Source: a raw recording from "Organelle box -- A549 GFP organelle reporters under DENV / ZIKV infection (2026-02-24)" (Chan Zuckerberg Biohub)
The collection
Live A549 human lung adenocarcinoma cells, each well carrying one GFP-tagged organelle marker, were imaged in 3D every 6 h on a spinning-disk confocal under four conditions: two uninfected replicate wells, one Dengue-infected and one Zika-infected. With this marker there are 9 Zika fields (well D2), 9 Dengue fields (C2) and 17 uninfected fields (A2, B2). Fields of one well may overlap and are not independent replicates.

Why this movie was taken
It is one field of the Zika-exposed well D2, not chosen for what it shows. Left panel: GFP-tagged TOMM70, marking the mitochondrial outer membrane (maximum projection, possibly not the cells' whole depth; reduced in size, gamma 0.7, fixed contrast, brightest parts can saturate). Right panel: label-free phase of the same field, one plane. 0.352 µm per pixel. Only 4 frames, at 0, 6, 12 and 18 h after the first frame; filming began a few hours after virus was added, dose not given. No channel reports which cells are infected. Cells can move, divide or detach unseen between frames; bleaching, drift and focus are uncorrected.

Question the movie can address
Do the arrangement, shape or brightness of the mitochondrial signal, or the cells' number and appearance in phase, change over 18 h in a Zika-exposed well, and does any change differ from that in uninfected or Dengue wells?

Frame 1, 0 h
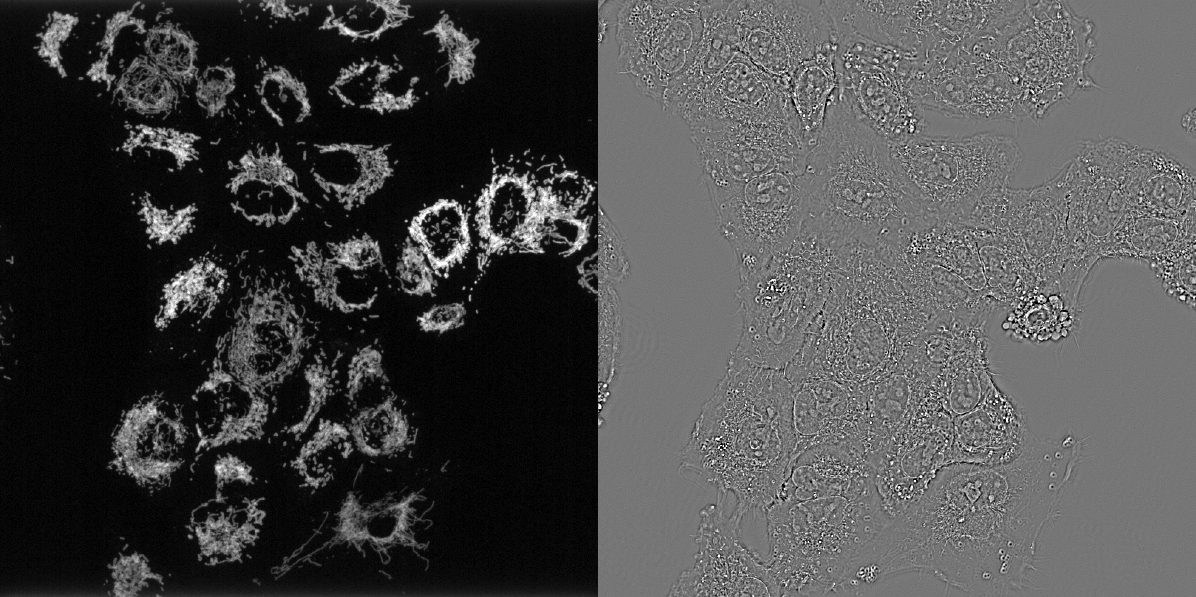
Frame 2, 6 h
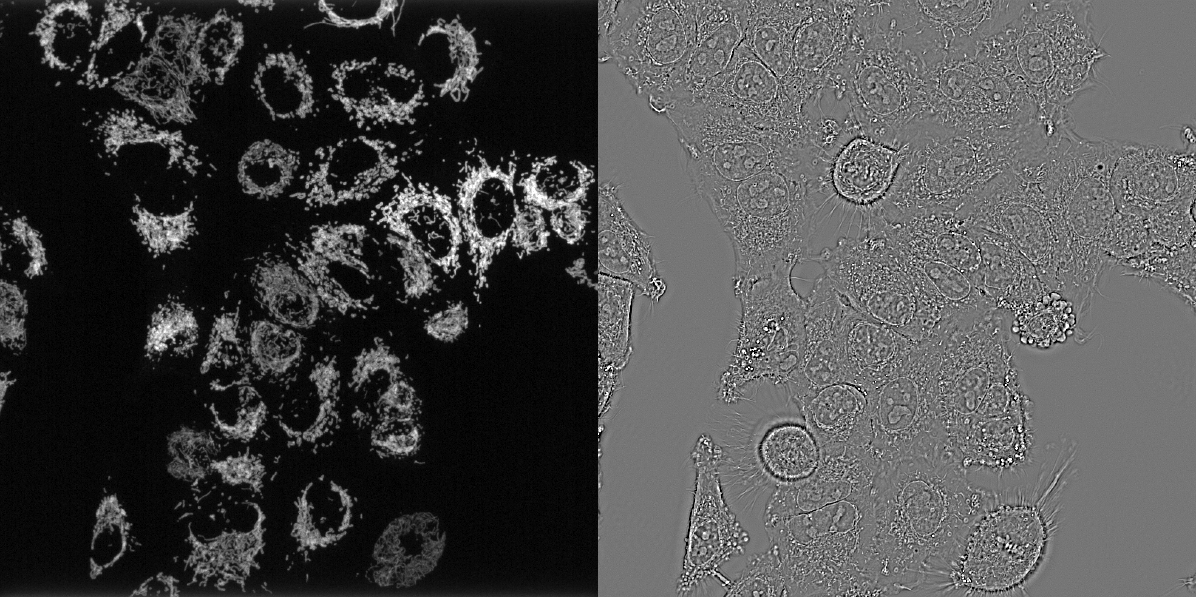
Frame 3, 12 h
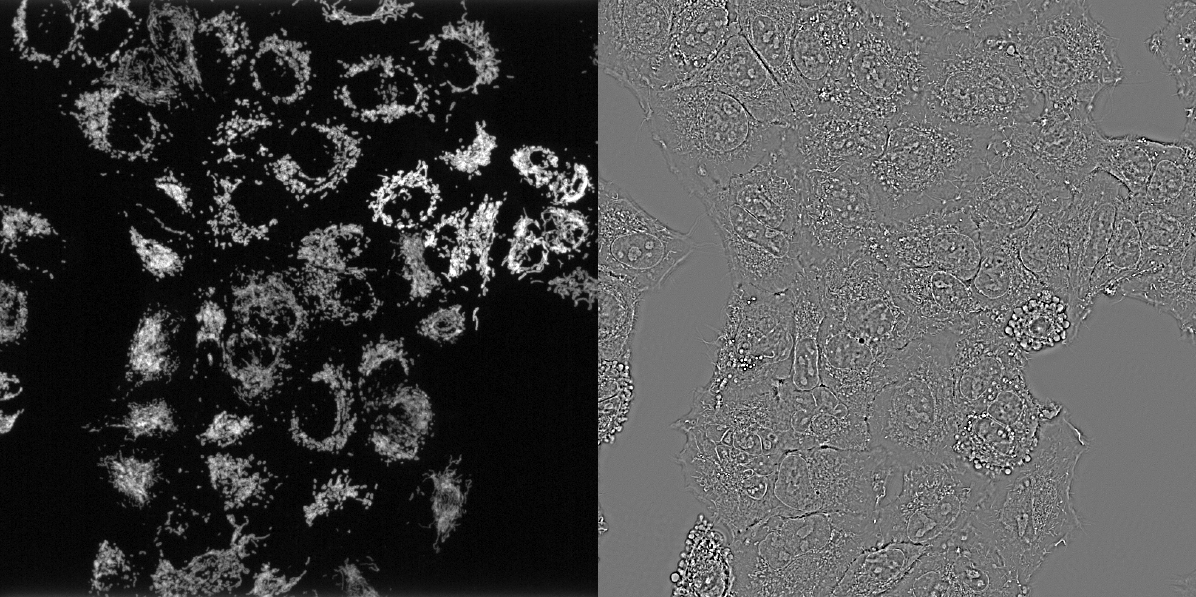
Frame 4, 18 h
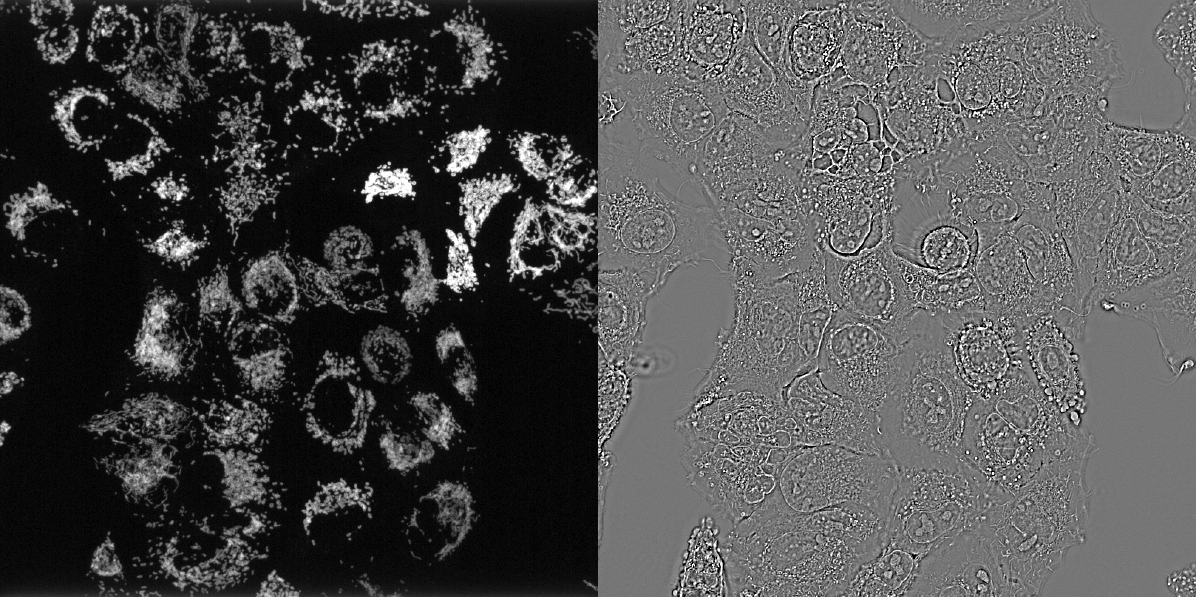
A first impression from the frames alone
Both multi-nucleus sites lie where a cell was in mitosis at 6 h; the third mitosis leaves one clearly matching cell. The notes treat the lower-left nucleus-like bodies and the upper-middle clear compartments separately. The frames suggest a shared history. A smooth rounded cell with retraction fibres stood at about each site at 6 h. By 12 h flat cells occupied both places. By 18 h both sites held crowded rounded bodies, some with nucleolus-like spots. At the lower-margin mitosis one dim cell clearly occupies the place at 12 and 18 h, although a second daughter could lie at or beyond the field edge. Faulty segregation, cytokinesis failure or refusion of daughters could link these outcomes. Zika has been reported to disturb mitosis in neural progenitors, but A549 is an aneuploid cancer line and an uninfected field also has a cell with several nucleus-like bodies. The position match is seen; the lineage is inferred across 6 h gaps.

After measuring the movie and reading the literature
One likely faulty division; Zika link unproven
In a Zika-exposed well, one of three dividing lung cancer cells seems to leave offspring with nuclei broken into many pieces, but lineage and DNA were not imaged, and an uninfected division shows a milder, two-lobed form.

What could not be tested comes first: no DNA, membrane or infection signal and 6 h gaps, so descent and cause are inferred throughout.

Cells round up to divide. Three did so at 6 h in this field, and at the two island sites the mother is seen at 0 h. The crowded sites at 18 h lie about 8 and 12 µm away. Drift could not be measured well, and the sites were chosen after the fact.

The sites do not share a history. At the lower site, 1 of 3, many small nucleus-like bodies are already there at 12 h, between two mitochondrial masses whose sum (836) is near the mother's (956). Other neighbour pairs match as well in 2 of 27 comparisons, so this is weak support for descent. The simplest reading is badly shared chromosomes and fragmented daughter nuclei, in one cell or two. At the upper site two ordinary-looking flat cells stand at 12 h; several bodies amid smooth angular compartments appear only at 18 h. A direct mitotic failure fits poorly; vacuoles or gaps fit better. At the lower margin, one or two daughters cannot be decided.

The controls cut both ways. In uninfected1_6 a rounded cell with a metaphase-like bar is followed by two facing cells of equal mitochondrial signal, each with a two-lobed nucleus. That is the same class of error, but milder. Strong fragmentation at the next frame was seen in 1 of 5 Zika, 0 of 10 uninfected and 0 of 4 Dengue mitoses; with two-lobed or doubtful nuclei the counts are 1 of 5 (2 with the upper site at 18 h), 1-2 of 10 and 0-1 of 4. These numbers show no difference. Many-part nuclei were also seen in ZIKV_1 without a captured mitosis, and were noticed in none of the four uninfected and Dengue fields. This leaves a Zika effect open, but both Zika fields come from one well and scoring was not blind.

The projection affects GFP sums, not the phase bodies; a single phase plane can however split a lobed nucleus or merge overlapping cells.

Zika-linked micronuclei in neural progenitors (PMC5180086) and multipolar spindles in HeLa (PMC5303270) are published. That A549 is aneuploid and error-prone is established knowledge. What is left is one probable faulty division in A549, cause unknown. Blind scoring of the archive's predicted nucleus and membrane channels in all 35 fields would be the cheapest test.

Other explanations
1. Zika-induced mitotic failure, 15-20%. For: published in neural progenitors and as multipolar spindles in HeLa; strong fragmentation seen only in Zika fields. Against: 1 of 5 versus 0 of 10 mitoses, Fisher p = 0.33 by hand; one well; no infection marker; scoring after the fact.
2. Already multi-body cells moved in: 20% lower, 20% upper. For: 6 h gaps, weak drift check, GFP match reached by 2 of 27 pairs. Against: no such cell nearby at 6 h.
3. Virus-type vacuolation at the upper site, about 25%. For: smooth compartments; Zika vacuoles known in other cells. Against: one clear site; gaps between cells or changed focus also fit.
4. Cytokinesis failure or refusion: 10-15%. Two equal GFP masses at 12 h fit two sisters at least as well; contact at 18 h does not show fusion; no membrane marker.
5. Interphase lobing: ZIKV_1 cells went from one apparent nucleus to 3 or more bodies with no captured mitosis, though one could fall between frames.

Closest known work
Nearest: PMC5180086 (opened): Zika in human neural progenitors, H2B imaging every 10 min, more lagging chromosomes, micronuclei and multipolar divisions than mock; abnormal mitoses also in mock. Same: proposed path from mitosis to micronuclei. Differs: cell type, DNA marker, at least 500 mitoses per condition. Left as new here: only one unproven A549 example.
PMC5303270 (opened): Zika and dengue-2, centriolar foci and multipolar spindles in HeLa, fixed cells.
PMC9555206 (opened): Zika vacuoles in neural progenitors; cites massive vacuolisation in HeLa, fibroblasts and astrocytes (Monel 2017, not opened).
PMC9431523 (opened): Zika cytopathic effect in A549 by impedance; passages read do not describe multinucleation.
PMC8035210 (opened): newborn cells tracked after CENP-E inhibition; multinucleation blocks proliferation and has been linked to mitotic slippage. No virus.

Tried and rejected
My first draft called the uninfected example multi-lobed with 2-3 lobes; on re-reading a check the third body belongs to a neighbour with its own mitochondria, so it is two-lobed and the control is weaker. Dengue 0 of 4 became 0-1 (a lobed nucleus at 18 h) and uninfected 1 became 1-2 (a doubtful double outline in uninfected1_7).
Mass conservation was too weak for lineage (2 of 27). The uninfected example cannot show conservation: its rounded mother reads 317 against 557 + 568, and there is no earlier frame. Rounded cells read low (268 versus 950 at the lower site).
Phase registration failed. Texture was contaminated by edges. The margin box sum 281 to 139 cut the cell and was dropped. Fisher tests printed in a check used 7 uninfected mitoses and are superseded by counts of 10.
ARTEFACT CHECK: the GFP maximum projection overlays depths and may miss tops of rounded cells, so it affects GFP totals. The bodies are in the single phase plane, not the projection, but one plane can cut a lobed nucleus into separate pieces or show overlapping cells as crowded bodies. Phase contrast is higher at 18 h, so a focus change could sharpen borders. Four frames 6 h apart hide divisions and migration.

